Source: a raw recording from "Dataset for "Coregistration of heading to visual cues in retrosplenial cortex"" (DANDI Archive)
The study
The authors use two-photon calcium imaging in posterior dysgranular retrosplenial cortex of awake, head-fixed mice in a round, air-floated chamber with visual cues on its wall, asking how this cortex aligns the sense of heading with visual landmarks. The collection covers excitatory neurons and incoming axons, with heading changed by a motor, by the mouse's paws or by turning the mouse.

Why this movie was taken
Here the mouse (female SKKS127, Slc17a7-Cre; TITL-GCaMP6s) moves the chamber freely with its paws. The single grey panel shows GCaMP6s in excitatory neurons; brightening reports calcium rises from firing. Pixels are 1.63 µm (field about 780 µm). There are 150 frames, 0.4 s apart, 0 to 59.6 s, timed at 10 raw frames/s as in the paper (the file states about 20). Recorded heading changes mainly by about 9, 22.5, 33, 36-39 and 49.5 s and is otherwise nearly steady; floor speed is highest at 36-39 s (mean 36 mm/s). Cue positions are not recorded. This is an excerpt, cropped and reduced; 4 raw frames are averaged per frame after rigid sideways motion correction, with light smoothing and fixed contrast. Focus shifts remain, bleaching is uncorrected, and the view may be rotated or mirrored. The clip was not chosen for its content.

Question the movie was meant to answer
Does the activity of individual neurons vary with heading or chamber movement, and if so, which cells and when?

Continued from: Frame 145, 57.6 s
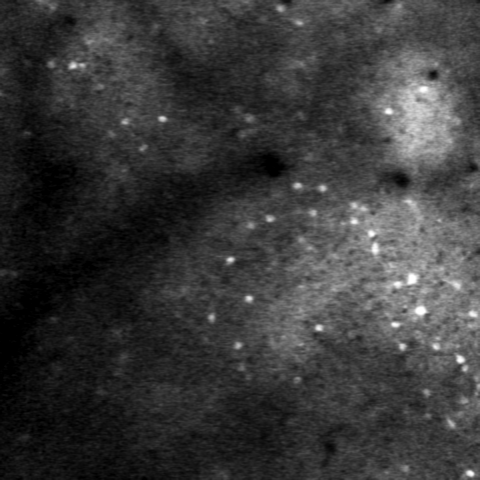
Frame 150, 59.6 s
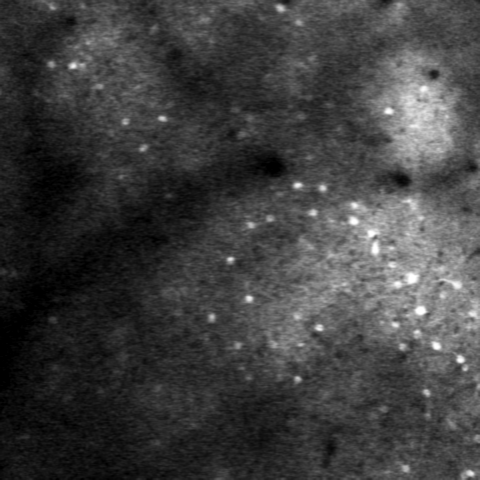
The curved-process cell dims briefly and recovers with heading nearly steady, which weakens its case as a movement-related neuron. It had stayed visible since the 49.5 s turn; its soma and process, probably a dendrite, are weak at 57.6-58.4 s and clear again by 59.2 s. A small burst would fit, yet the neuropil brightens over the same second, so shared input or a slight depth change could also restore it.

Between the large round neuron and the process-bearing cell, a soma rises from faint at 57.6 s to clear by 58.4-58.8 s, then weakens slightly by 59.6 s, a plausible calcium rise. It lies where the partly hollow profile appeared at 14 s, so it is probably the same cell. Another nearer the darker tissue, which rose at 57.2-57.6 s, stays bright. A soma just above the pyramid-shaped neuron is clear by 58.4 s, while one below the vessel shadow dims. Sensor-free gaps open across the shadow by 59.6 s, indicating some drift.

Over the minute, several neurons are calcium candidates and one group recurs with movement, but none is shown to follow heading or paw movement independently of depth.

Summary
Excitatory neurons in retrosplenial cortex combine heading and landmark signals, according to other work. When they fire, calcium enters and GCaMP6s brightens, then decays over a second or more. Here a recurring set of neurons, including somata in the darker tissue, came into view each time the mouse turned the chamber: in the first two seconds, at 8-10, 22-24 and 32.4-34 s, through much of the long 34.5-39 s turn, and weakly at 49-50 s. A second set faded meanwhile and returned within a few seconds, as at 10.8-12.0 and 42.8-44 s. Small sensor-free gaps away from bright cells rearranged in step, so paw effort moving the brain in depth is the main explanation. The neuropil, the mixed dendrites and axons, brightened with most turns but also at rest, as at 18.0 s, when the gaps did not change; shared input fits that better. Some single-cell rises match the depth pattern poorly and fit calcium: one peaking at 6.0 s near the darker tissue, one flashing at 16.8 s and halving by 18.8 s, and a staggered group at 54.8-58.4 s.

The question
The movie answers this only in part. The recurring set accompanied every recorded turn, each ending at a different heading, and faded while heading was held, so it follows movement or displacement, not direction. The clearest single candidate, a soma below the vessel shadow, lit at every turn and stayed high from 36.0 to about 41 s, but it also lit at 56.4 s with heading steady. The curved-process cell brightened within the 9, 22.5, 33 and 49.5 s turns, but also at 43-45 s. Running shifts the cortex by micrometres in other preparations [PMC7318612], and depth was not recorded here. The head is fixed, so the vestibular drive that dominates turning signals in this area [PMC8823706] is absent. Few turns and no cue positions leave heading tuning unresolved.

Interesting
1. Two neuronal sets alternate. The views at 1.6, 9.2 and 23.2 s closely match, and the set lost at 9 s returns by 12 s. Two brain depths are likelier than two network states (moderate confidence, because gaps switch too). Matching frames to a depth stack, or adding a calcium-insensitive marker, would separate them.

2. Several somata rise while the mouse is still: one near the field edge is bright at 14.8-21 and 41-48 s and declines around the next turn. It could be firing between movements or lie at the resting depth (low confidence). Imaging several planes through repeated turns would test this.

3. The pyramid-shaped neuron and its round neighbour look bright almost throughout, but both are mostly at the display's upper limit, so this says little about their calcium. High sensor level is my guess (low confidence). Unclipped raw data, a second fluorophore for expression and targeted electrical recording would tell.

